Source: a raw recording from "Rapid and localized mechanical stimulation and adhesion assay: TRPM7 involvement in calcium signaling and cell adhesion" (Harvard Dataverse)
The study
The authors built a device that vibrates a soft gel beside a cell with a glass probe, and tested how substrate coating and the ion channel TRPM7 bear on adhesion and on calcium signalling in human umbilical vein endothelial cells (HUVECs).

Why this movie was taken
It is one of many single-field recordings comparing TRPM7 siRNA with non-targeting siRNA; it was not chosen for what it shows. From the file name, this is a TRPM7 siRNA cell, electroporated 2 days earlier, on fibronectin-coated 20 kPa polyacrylamide at 37 °C. Left: DIC. Right: same field, YPet/ECFP ratio of the Cameleon calcium sensor (higher = more calcium), log colour scale: blue 1.5 or less, cyan 2.0, green 2.7, yellow 3.7, red 5 or more. Brightness follows sensor fluorescence; colour in dim areas is unreliable. 40x widefield, about 0.4 µm per pixel (inferred). 15 unevenly spaced frames: 0, 30, 60, 90, 120, 244, 249, 259, 269, 279, 289, 299, 329, 359, 389 s. One stimulus falls in the unfilmed gap between frames 5 and 6: probe set about 6 µm from the cell edge, vibrated briefly (about 207 Hz), lifted. Probe position is not logged. Fluorescence was smoothed and background-subtracted; no bleach or drift correction.

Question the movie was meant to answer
Does the calcium ratio in this TRPM7 siRNA-treated cell differ before and after the vibration, and if so where and for how long?

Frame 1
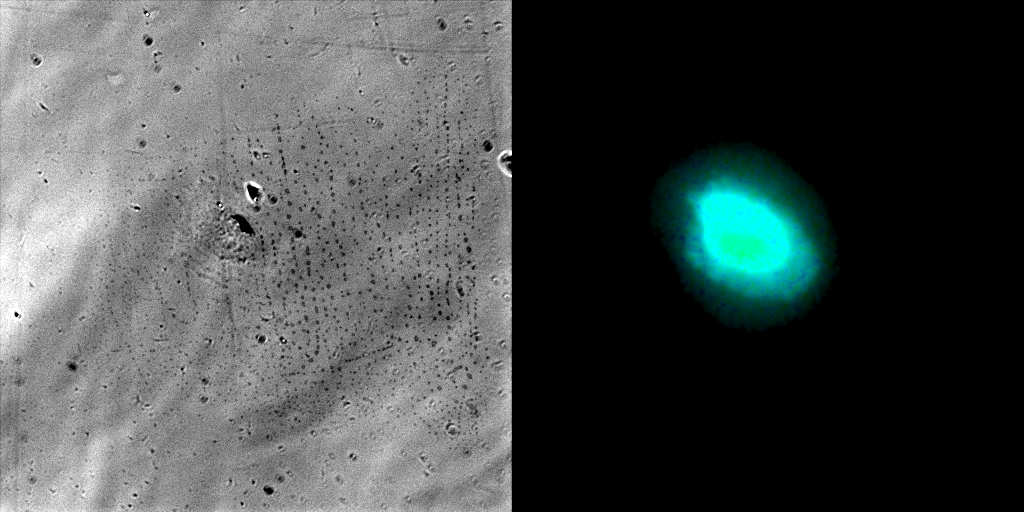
A single human umbilical vein endothelial cell, spread on soft fibronectin-coated gel, is holding its calcium at a fairly even resting level before any stimulus. Endothelial cells grip fibronectin through integrins linked to actin, so gel movement can pull on adhesions and membrane. In earlier work with this vibration method, such force admitted calcium through plasma-membrane channels, and ER release spread it across the cell (PMC3203865); pumps then restore the low resting level. TRPM7, a channel fused to a kinase, passes calcium and magnesium and is a candidate link between force and calcium. Here siRNA should have reduced it, though the frame cannot show by how much. The later vibration asks whether the cell still answers when TRPM7 is depleted.

Cameleon reports calcium because calcium-bound calmodulin folds onto its partner peptide and increases ECFP-to-YPet energy transfer. The ratio is near 2.05 across most of the bright cell body and slightly higher, about 2.2, in one central patch. That patch overlies the granular, organelle-rich centre in DIC, so it may be the thick nuclear or perinuclear region; a real calcium difference and a thickness or background effect are both possible. The thin margins are nearly invisible in DIC, and the dim surrounding halo is too weak to read as peripheral calcium.

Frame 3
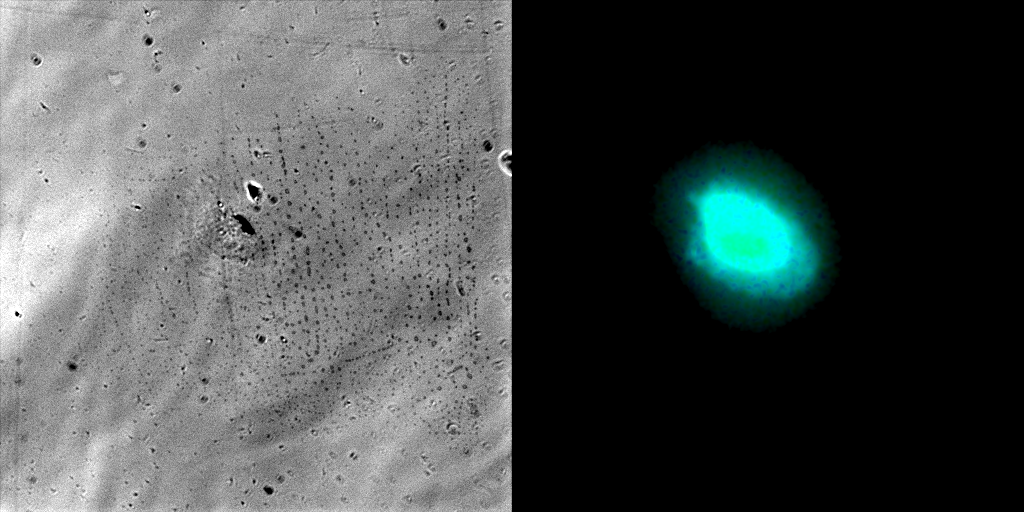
The cell keeps its cytosolic calcium at rest through this first pre-stimulus minute (this third frame was logged at 60 s). The Cameleon ratio stays near 2.05 across the cell body in all three frames, with no spike, wave or lasting drift, so calcium leak into the cytosol is probably balanced by SERCA and plasma-membrane pumps. Endothelial cells can oscillate spontaneously, but nothing like that appears here, although a transient much shorter than the 30 s sampling could be missed.

The slightly higher central patch keeps its place and approximate level. A brief local ER release would normally fade within seconds, so this persistence favours a stable feature, such as the thick perinuclear region or a local difference in sensor or background, though a steady calcium difference remains possible. The granular centre stays put to well under a micrometre, but the sensor-bright margin on the pointed side has drawn in by roughly half a micrometre, within what slow cell crawling would give. This quiet baseline says nothing by itself about TRPM7's role.

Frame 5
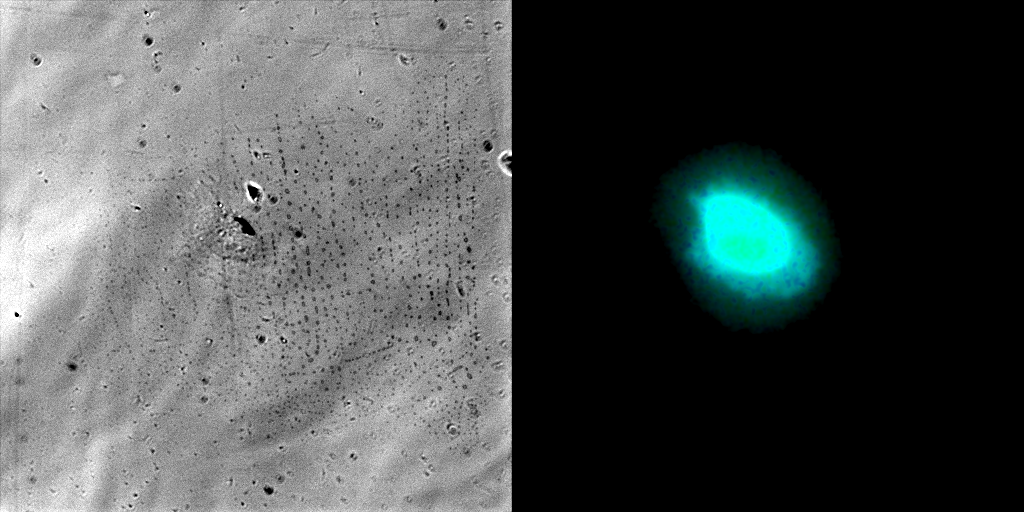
The cell is still holding its cytosolic calcium at rest, and this fifth frame (logged at 120 s) is the last one before the vibration. The Cameleon ratio stays near 2.05 across the cell body. The central patch reads higher at 90 s, but the opposite rim falls by about 3% in the same frame and both revert by 120 s; a whole-cell tilt like that points to a small offset between the YPet and ECFP images rather than calcium. Two minutes without a sustained rise or slow drift suggest that entry, ER leak and pumping remain balanced, and that bleaching is not visibly shifting the ratio at this sampling.

The cell is not entirely still. Its pointed end has been drawing in steadily, by about 0.9 µm since the start, and the granular centre has crept a few tenths of a micrometre the same way while the gel stayed fixed. Slow withdrawal of a trailing process, as in a crawling cell, would do this, and it began before any probe contact. There is no rounding or detachment. In the earlier study with this method, imaging was paused to place the probe and resumed immediately after the vibration (PMC3203865), so most of the coming two-minute gap is probably set-up rather than response time.

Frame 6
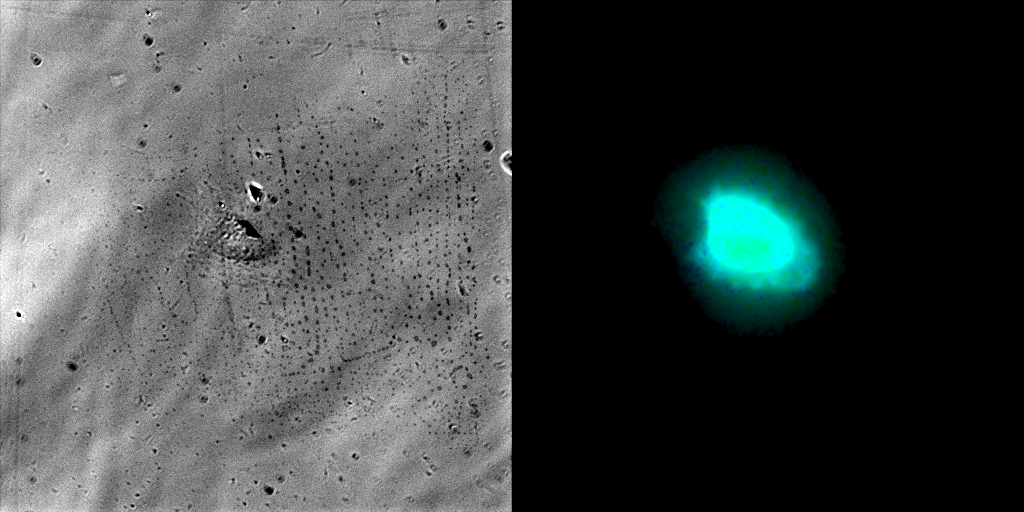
The cell's calcium is at or very close to rest in this first frame after the vibration (logged at 244 s). The Cameleon ratio is still near 2.05 across the body and the central patch is unchanged. Filming resumed at once after the probe was lifted, so the unfilmed gap was mostly probe set-up and this frame should catch an early response. In five other recordings from this study, with either siRNA, the first frame after the gap already shows a local rise of about 8% to over 100%. Here the only candidate is a rise of about 3% along one stretch of the rim. It stands a little above baseline scatter and could be a very weak local entry of calcium, but it is below the 10% change the earlier study required for a response (PMC3203865). A response beginning later is still possible.

The cell's form has changed. Its pointed end has drawn back about 4 µm since 120 s and looks blunt, and the granular centre, now with a darker, better-defined lower border, has moved about 1.5 µm the same way, both more than the field shifted. Partial release of adhesions at that end, with actomyosin pulling the cell body along, probably explains this. It continues the creep seen before the stimulus but is faster, and the vibration, the probe landing or a spontaneous release could each have triggered it. The cell remains attached, with no clear rounding.

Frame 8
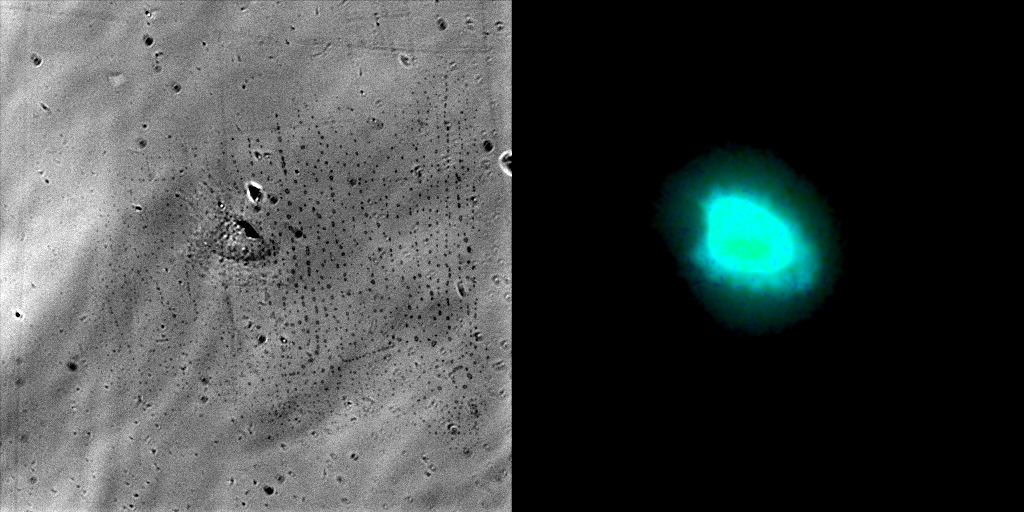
The cell is still at resting calcium, with no late response under way in the roughly 15 s since the first post-vibration frame (this one was logged at 259 s). The Cameleon ratio stays near 2.05 across the body, and the slightly higher central patch keeps its place and level within the usual flicker. The faint rise along one stretch of rim has dropped to about 1% within 5 s and is now inside baseline scatter, so if it was calcium it was small, local and quickly cleared, without recruiting a wave. Endothelial calcium waves generally rise and spread over seconds, and frames 5 to 10 s apart would probably have caught one starting now. ER refilling would not show in this cytosolic ratio.

The drawn-back pointed end has not re-extended, and the granular centre keeps its new position. Specks on the gel away from the cell are as sharp as before the gap, so a general focus shift does not account for the change, and a real partial retraction is likelier. Fast recoil is over, and there is no further rounding. TRPM7's role cannot be read from this cell alone.

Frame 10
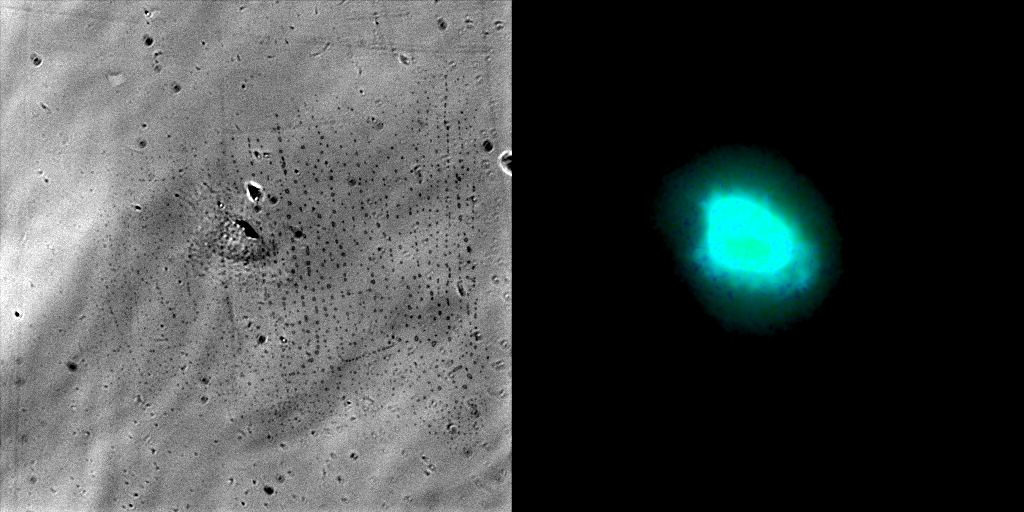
The cell keeps its cytosolic calcium at rest through this frame (logged at 279 s), 35 s after the first post-vibration view. The Cameleon ratio stays near 2.05 across the body. The slightly higher central patch looks a little broader in the intervening frame and then returns, which is flicker rather than a local release, and the speckled values at the dim margin are too weak to read.

In endothelial cells generally, strong ER release is often followed by store-operated entry through STIM and Orai, which can hold calcium raised for minutes. No such plateau is present here. In five other recordings from this study, with either siRNA, the local rise lasted at least about 40 s after filming resumed, so an ordinary response would have overlapped these frames. A very small or absent response therefore fits best, although an unusually brief one before the first frame cannot be excluded.

The cell remains attached, its blunted pointed end holding where it was without further fast retraction. None of this can be assigned to TRPM7 depletion from one cell.

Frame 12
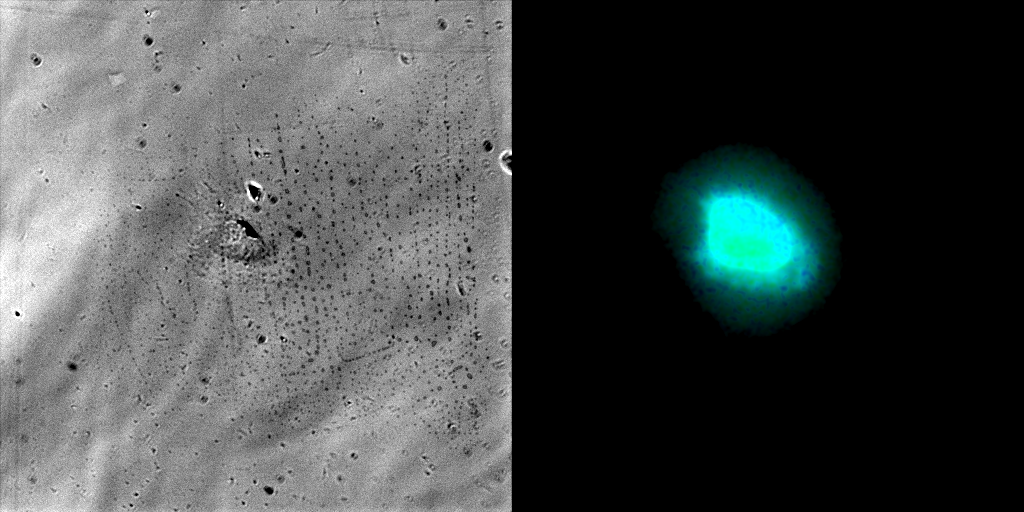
The cell still holds its cytosolic calcium near rest at this frame (logged at 299 s), 55 s after filming resumed. The Cameleon ratio stays around 2.05 across the body, with no wave, spike or plateau.

One small difference appears in this last frame: the central patch and the rim below it look marginally higher, while the sensor-bright region on the upper side reads about 2% lower and more speckled. A calcium release would be expected to spread through the cytosol and raise neighbouring regions, not lower one side as the other rises. The same opposed tilt appeared at 90 s, before any stimulus, so a slight offset between the YPet and ECFP images explains it better than calcium.

The cell remains attached, its pointed end still drawn back but not retracting quickly, so neither calcium nor cell form shows a delayed response. With nearly a minute of close sampling since the vibration, a response of usual size and duration is unlikely to have been missed.

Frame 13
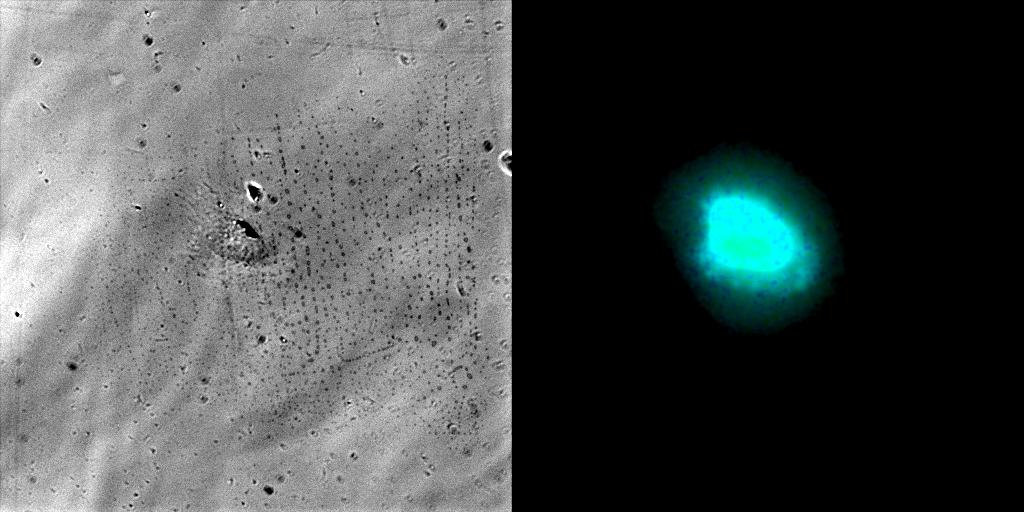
The cell's cytosolic calcium is still at rest at this frame (logged at 329 s), 85 s after filming resumed. The Cameleon ratio remains a little above 2.0 across the body. The opposed difference in the previous frame has partly gone: the central patch has slipped back and the upper side reads more evenly, though it stays low because the whole body now reads about 1% below its pre-vibration level. A fall this small and uniform is better explained by sensor bleaching than by extra calcium removal, since a non-targeting siRNA cell in this study drifts down by a similar amount before stimulation.

Sampling is back to 30 s, so a brief spontaneous spike could now pass unseen, but a sustained rise or slow oscillation should not. The near match to the pre-vibration level suggests that leak, entry and pumping are balanced much as before.

The granular centre stays attached, and the pointed end remains drawn back without re-extending, so the retraction seen after the gap was not a passing distortion of the gel.

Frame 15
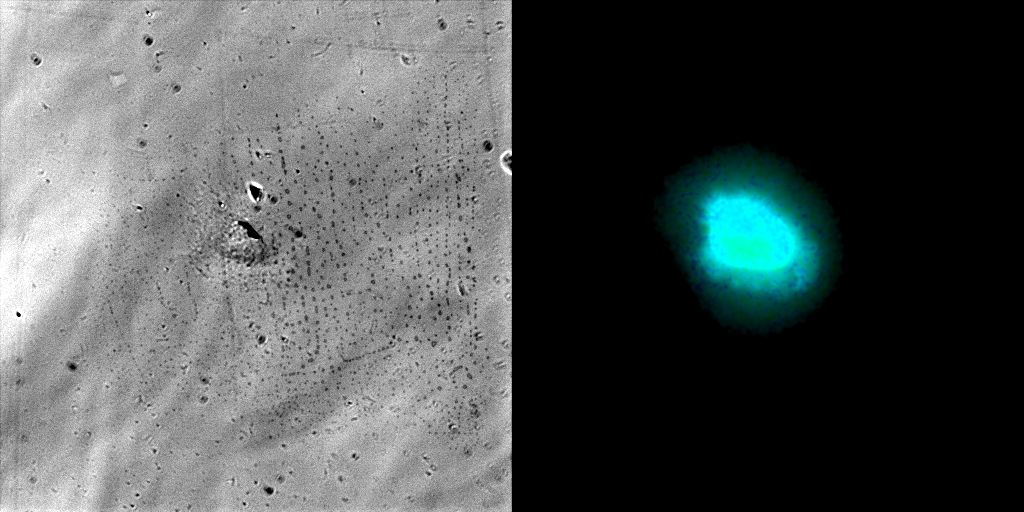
The cell ends the recording with its cytosolic calcium still near rest, 145 s after filming resumed. The Cameleon ratio stays around 2.0 across the body, with no wave, plateau or slow oscillation, so leak, entry and pumping probably remain balanced much as before the vibration.

The ratio is now about 2% below its pre-vibration level, the lowest of the recording. The fall covers the central patch as well as the upper side, so calcium is not rising in the centre; the patch stands out only because its surroundings have dimmed slightly more in ratio. Gradual sensor bleaching is the likeliest cause, and a slight settling of resting calcium cannot be excluded. The pointed end stays drawn back and has crept in by a further half micrometre or so since 244 s, while the cell remains attached.

For this TRPM7 siRNA cell, then, no sustained calcium difference separates the filmed periods before and after vibration, and at most a 3% rise along one stretch of rim marked the first frame. Five other recordings from this study, including three TRPM7 siRNA cells, show larger rises in their first frame, so this cell responded unusually weakly or not at all. With one cell, an unlogged probe position and no measure of knockdown, that cannot be credited to TRPM7 loss.

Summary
Endothelial cells grip fibronectin through integrins linked to actin, so a moving gel can strain adhesions and membrane. In earlier work with this vibration method on HUVECs, calcium entered through plasma-membrane channels and ER release spread it across the cell (PMC3203865); SERCA and plasma-membrane pumps then restore rest. TRPM7 is a candidate entry route, presumably reduced here by siRNA.

This HUVEC kept its Cameleon ratio near 2.05 across the cell body from 0 to 120 s, with a central patch near 2.2 over the granular organelle-rich region. After the unfilmed vibration it was again near 2.05 at 244 s, with no spike, wave or plateau, and drifted about 2% lower by 389 s, probably through bleaching. One stretch of rim read about 3% high at 244 s and was back within baseline scatter by 259 s. Opposed differences within the cell at 90 and 299 s look like small offsets between the two sensor images. The cell's form did change: its pointed end crept in by about 0.9 µm before the vibration, drew back about 4 µm between 120 and 244 s, and stayed back while the cell remained attached.

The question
The movie answers this largely in the negative. The cell shows no sustained calcium rise after vibration anywhere in its readable body. The gap from 120 to 244 s was mostly probe set-up, because filming resumed at once after the vibration, so the first frames should catch a typical response. In five other recordings from this study (three TRPM7 siRNA, two non-targeting), the first frame already showed local rises of about 8% to over 100% that lasted at least 40 s. Here the most that can be claimed is the 3% rim rise for under 15 s, below the 10% threshold used in the earlier study (PMC3203865) and barely above scatter. A response over within the seconds before filming resumed, or confined to the unreadable dim margins, cannot be excluded. The other three TRPM7 siRNA cells responded, so with no logged probe position or knockdown measurement, this weak or absent response says nothing firm about TRPM7.

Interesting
First, the pointed end's withdrawal. It moved far more than the field, the granular centre shifted about 1.5 µm the same way, and gel specks stayed sharp, so retraction is fairly likely and a focus shift less so. Because the creep began before the stimulus, vibration may have hastened the release of a trailing process or merely coincided with it. Filming through the gap with a membrane or adhesion marker, sham probe lowering and a myosin inhibitor would separate these.

Second, the faint rim rise at 244 s. It could be weak calcium entry that failed to recruit ER release, or noise and motion between the two sensor exposures; confidence is low. Frames every second, a logged probe position, and EGTA or gadolinium would test it.

Third, the central patch stays slightly higher than the rest of the body throughout. It could reflect nuclear or perinuclear calcium, or thickness and background; that it persists is fairly certain, its cause is not. A nuclear stain, confocal imaging and a calcium-insensitive sensor would separate these, and histamine or ATP at the end would show whether this cell can still signal.

